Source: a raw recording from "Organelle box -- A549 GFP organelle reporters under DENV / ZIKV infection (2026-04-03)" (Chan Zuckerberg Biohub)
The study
Live A549 human lung adenocarcinoma cells, each well carrying one GFP-tagged organelle marker, were imaged in 3D every 6 h on a spinning-disk confocal in two uninfected wells, one dengue-virus well and one Zika-virus well. With this marker there are 18 uninfected fields (wells A1, B1), 8 dengue fields (C1) and 9 Zika fields (D1).

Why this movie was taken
It is one uninfected control field from well B1, to set beside the infected fields; nobody chose it for what it shows. Left: GFP-tagged LAMP1, a lysosome marker, in grey, as the archive's maximum projection, which may not span the whole cell depth; gamma 0.7, fixed contrast, brightest parts can saturate. Right: label-free phase of the same field, one plane, reconstructed from brightfield. There are no nuclear, membrane or infection channels in the movie. Scale 0.352 µm per pixel. Only 4 frames, at 0, 6, 12 and 18 h after the first; filming began a few hours after virus was added to the infected wells. Cells can move, divide or detach unseen between frames. No correction for bleaching, drift or focus was added. Fields of one well may overlap and are not independent replicates.

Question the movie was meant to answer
Without virus, do the distribution and brightness of the LAMP1 signal, and the number, shape and arrangement of the cells, change or stay the same over 18 h?

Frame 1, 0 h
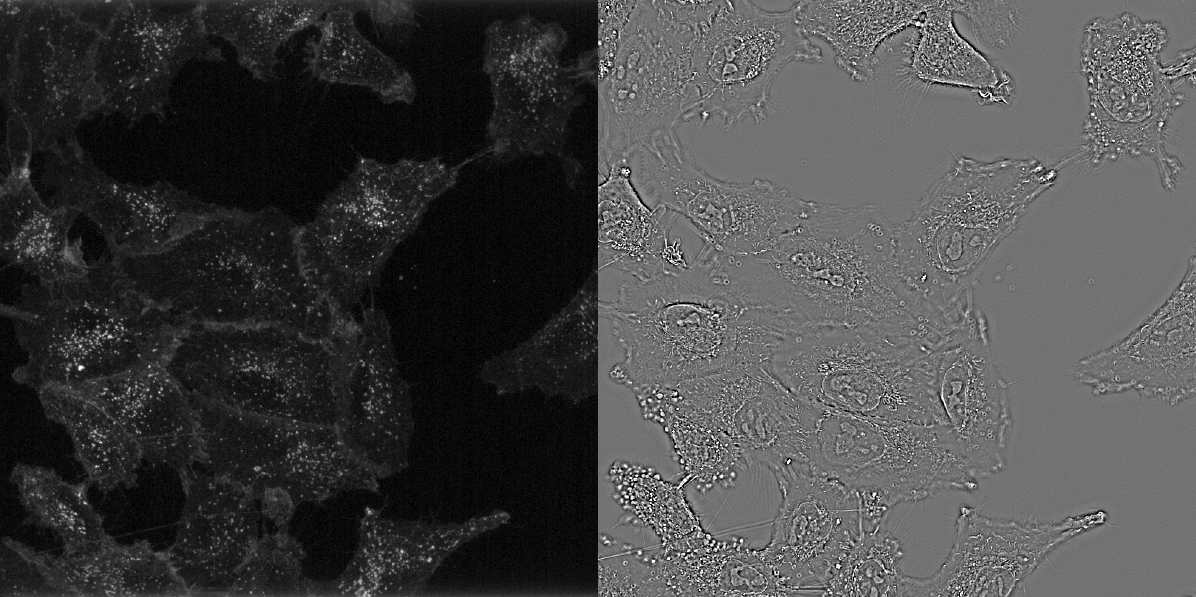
These A549 lung epithelial cells are sorting cargo into late endosomes and lysosomes, acidic compartments that digest endocytosed material and worn-out organelles. LAMP1 is a heavily glycosylated protein of their limiting membrane, so the GFP tag reports where those membranes are, not how acidic or active they are. In other work, dynein draws lysosomes along microtubules toward the cell centre and kinesins carry them outward, with nutrients, stress and viral infection shifting the balance (PMC9452499). This virus-free field tests how much that layout, and the cells themselves, drift over 18 h without infection.

At the start, the cells form a spread, incomplete sheet that covers about two thirds of the field, with wide open gaps. LAMP1 puncta are densest beside or around nuclei, which phase shows as ovals with nucleoli, and sparser toward the periphery, a normal-looking arrangement. Fainter LAMP1 marks cell margins and contacts; some probably sits in the plasma membrane, since much newly made LAMP1 passes through the cell surface and is endocytosed on its way to lysosomes in other cells (PMC13193097), and overlapping or folded edges would add to it in projection. Brightness differs between neighbours, perhaps through unequal expression or cell thickness. Edge cells extend tapered processes and fine fibres, suggesting attachment and possible motility. A few lower-left cells have beaded, vesicle-rich margins, possibly blebbing from stress, so not every uninfected cell looks quiescent. No cell is clearly in mitosis.

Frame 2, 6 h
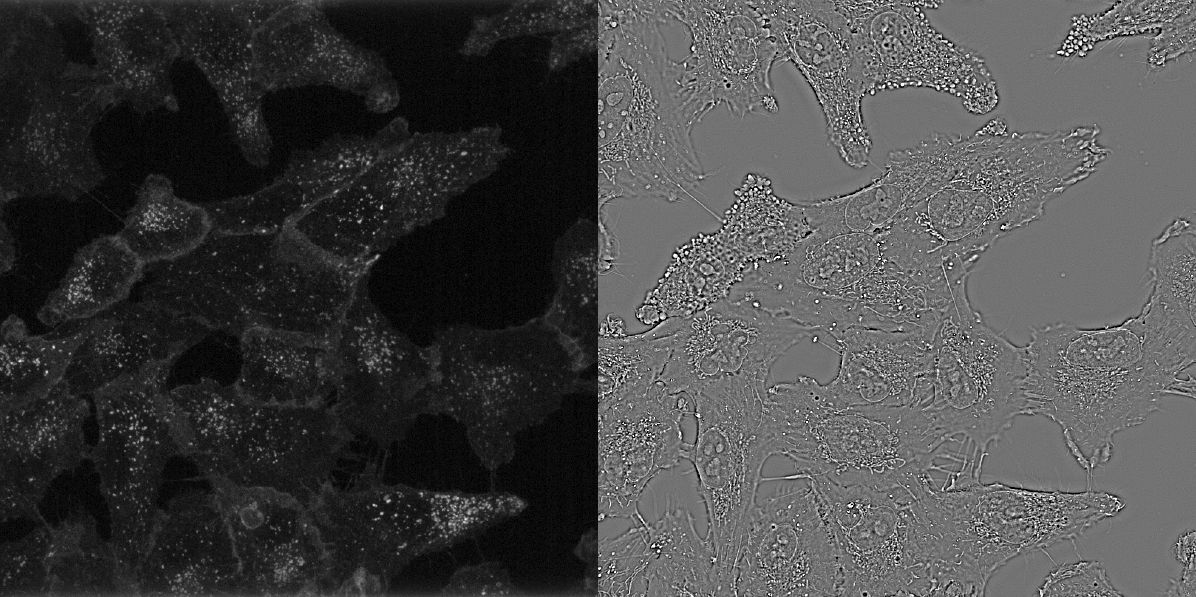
These uninfected cells are crawling and remodelling their contacts while keeping their lysosomal layout. A cell from the right margin now bridges to the central group, upper cells push blunt lobes into the gap, and new openings appear between neighbours; on balance the sheet gains ground, from about 64% to 72% of the field. Neighbours move in different directions, so stage drift alone cannot explain this. Actin-driven protrusion and rear detachment are the probable engine; fine strands at some edges look like retraction fibres.

LAMP1 puncta are still densest near nuclei. The brightest ones stand about 15% less far above the surrounding cell signal than at 0 h, while the fainter haze between them barely changes. A slight focus change, bleaching or less tagged protein per lysosome could each contribute. In the tapered lower-right cell, probably the same one as before, bright puncta now crowd between nucleus and tip, which could reflect polarity or simply thicker cytoplasm there.

Two compact, touching cells at the upper left have beaded edges and brighter LAMP1 margins. They could be recent daughters or partly retracted neighbours, but no division was captured. Among the lower cells, LAMP1 outlines a round body about 8 µm across, pressed against a nucleus: a large vacuole, or a rounded cell fragment engulfed by or lying on the cell. The lower-left region now holds flatter cells, so the earlier beading there may have been transient, or those cells may have moved away.

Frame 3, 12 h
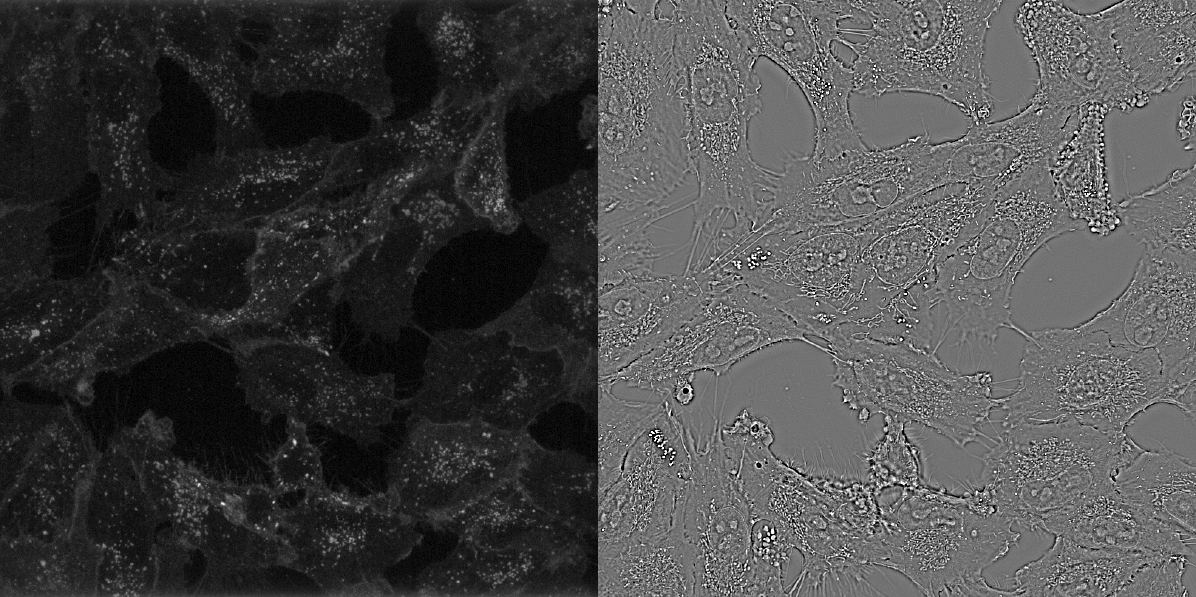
These uninfected cells are now spreading faster than they pull apart: the sheet grows from about 72% to 85% of the field, and the largest opening falls from roughly 9,000 to 1,600 µm². Upper cells have flattened and now meet the central group, and spread cells occupy much of the former right-hand gap. Against this trend, neighbours below the centre have separated around a new opening, now the largest in the field. Fine strands fringing its lower edge are probably retraction fibres left as attached cells withdrew. Six-hour gaps make individual cells hard to follow, so migration, spreading and unseen division could all contribute.

LAMP1 puncta remain densest near nuclei, and the brightest have dimmed by about another 15% relative to the cell around them, while the haze between them holds steady. One cell right of centre clusters them beside its nucleus, leaving its broad, thin, fibre-edged extension nearly empty. Lysosomes therefore do not fill every extension; cell thickness or microtubule reach may decide which ones they enter.

The upper-left compact pair is gone from its place, and beaded, narrow cells now appear elsewhere, favouring a passing state of retraction or stress. Some cells hold clusters of large vesicles in phase, of unknown identity; the lower-left clusters have no matching concentration of LAMP1.

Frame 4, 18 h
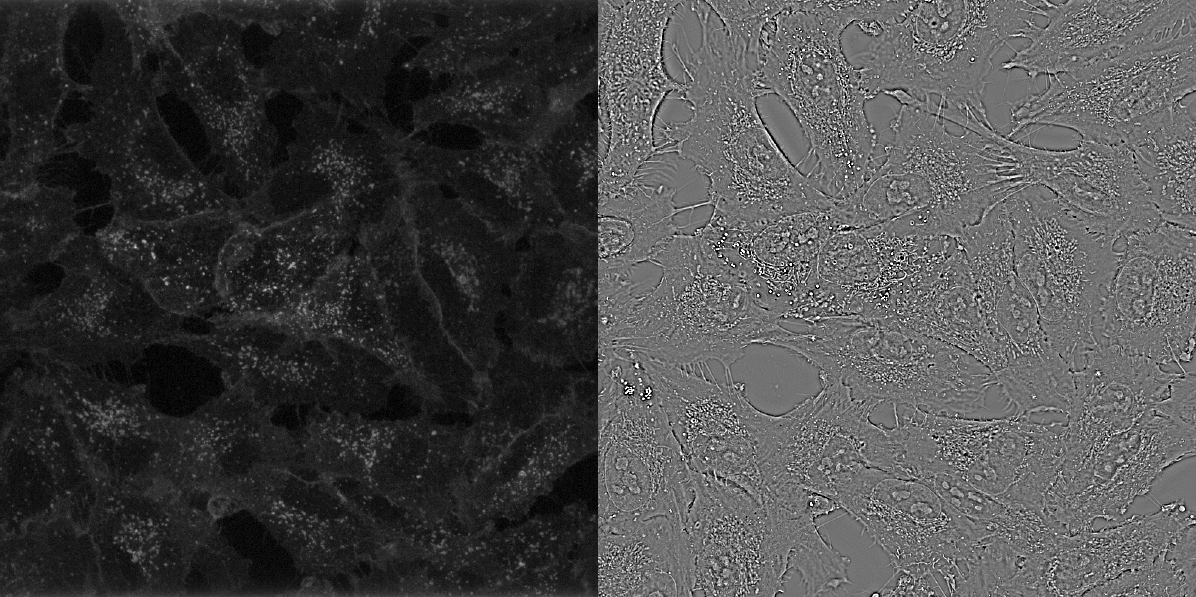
These uninfected cells continue to close their sheet, which now covers about 94% of the field. The wide opening below the central group has shrunk from about 1,600 to 570 µm², and the right-hand gap is filled by cells that meet along a long seam. LAMP1 faintly lines this seam, consistent with some plasma-membrane protein or overlapping edges. Closure is still incomplete: small openings remain between many cells, including a new one among the lower cells, and fine fibres span strained-looking contacts at the upper right. Migration and spreading probably drive this; unseen divisions may contribute, but no cell is visibly in mitosis.

LAMP1 puncta remain densest near nuclei. Across the field the brightest have dimmed again by about 15%, yet one central cell, probably the same since 0 h from its position and nucleoli, goes the other way: punctate LAMP1 around its nucleus rises from just below the field average at 12 h to about 1.7 times it. Phase now shows many coarse, dark-rimmed granules in the same area, so this cell and its neighbour may be enlarging or gathering lysosomes, although granules and puncta do not clearly match one for one. The narrow, beaded cells of 12 h are no longer evident, supporting a transient state, although detachment is possible.

So over 18 h without virus, cell shape and arrangement change greatly and bright puncta fade, while the lysosomes' preference for the nuclear region persists: rearrangement or modest dimming alone would not indicate infection.

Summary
A549 cells use late endosomes and lysosomes to digest endocytosed cargo and worn-out organelles. Tagged LAMP1 marks the membranes of these compartments, not their activity. Over the movie the cells remodelled an open, patchy sheet into a nearly continuous one, covering about 64, 72, 85 and 94% of the field in turn. At 0 h wide gaps separated the cell groups. By 6 h cells had extended lobes and bridged to neighbours, and two compact, beaded cells were present at the upper left. By 12 h cells had spread through much of the right-hand space while others separated around a new opening below the centre. By 18 h that opening was small and most cells touched. Migration and spreading, probably driven by actin and adhesion turnover, explain much of this; entry from outside and unseen divisions probably added cells. Throughout, LAMP1 puncta stayed densest near nuclei and sparser outward, while the brightest of them steadily faded. The placement is consistent with balanced motor transport along microtubules (PMC9452499), although the movie shows neither.

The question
Partly answered. Cell arrangement and shape clearly change: compare the gaps at 0 h with the near-closed sheet at 18 h, and the beaded cells at 6 and 12 h with their near absence at 18 h. Recognisable nuclei, counted by eye and including partial ones, rise from roughly 20 to 30, but I cannot separate division from immigration. LAMP1 distribution is broadly stable: in every frame puncta are about 1.4 to 2.3 times denser 5–15 µm from nuclear centres than 25–40 µm away, with cell-to-cell exceptions. Brightness does not stay the same. Total signal in the field rises by about a quarter as cells fill it, the haze within cells changes little, but the brightest puncta stand nearly 40% less far above their cells by 18 h. Saturation is negligible; slight blurring accounts for only part of the fall. Bleaching, cell flattening or less tagged protein per lysosome could explain the rest. Bright puncta also fade in the three other uninfected fields measured, from both wells, and in one dengue and one Zika field, so fading alone is not a sign of infection. One field cannot represent the uninfected wells; it shows that crowding and rearrangement occur without virus.

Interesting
1. One central cell runs against the fading: punctate LAMP1 around its nucleus goes from about 0.7–0.9 of the field average at 0–12 h to about 1.7 times at 18 h, when coarse vesicles crowd the same area in phase. The lower-left vesicle clusters at 12 and 18 h have no obvious LAMP1 match, so there may be two vesicle types. Lysosomes and lipid droplets are the leading candidates; lamellar bodies are less likely unless these cultures are old, since in one study A549 cells held plain lipid droplets at day 11 and multilamellar bodies by day 21 (PMC5085087). Identity uncertain; test with LipidTOX, ABCA3 or LAMP3 staining and LysoTracker.

2. Compact, beaded cells come and go (lower left at 0 h, upper left at 6 h, narrow cells at 12 h). They may be retracting, stressed or respreading after division; another field of this well holds smooth, rounded cells that could be dividing, and the beaded cells do not look like them. Transience is moderately likely, but detachment is possible. Test with 5-minute imaging plus annexin V and a nuclear marker.

3. Lysosome placement differs between extensions: puncta fill a tapered process at 6 h, but a broad, thin one is nearly empty at 12 h. Cell thickness or microtubule reach may decide this. Low confidence; test with tubulin labelling, full-depth stacks and Arl8 depletion.

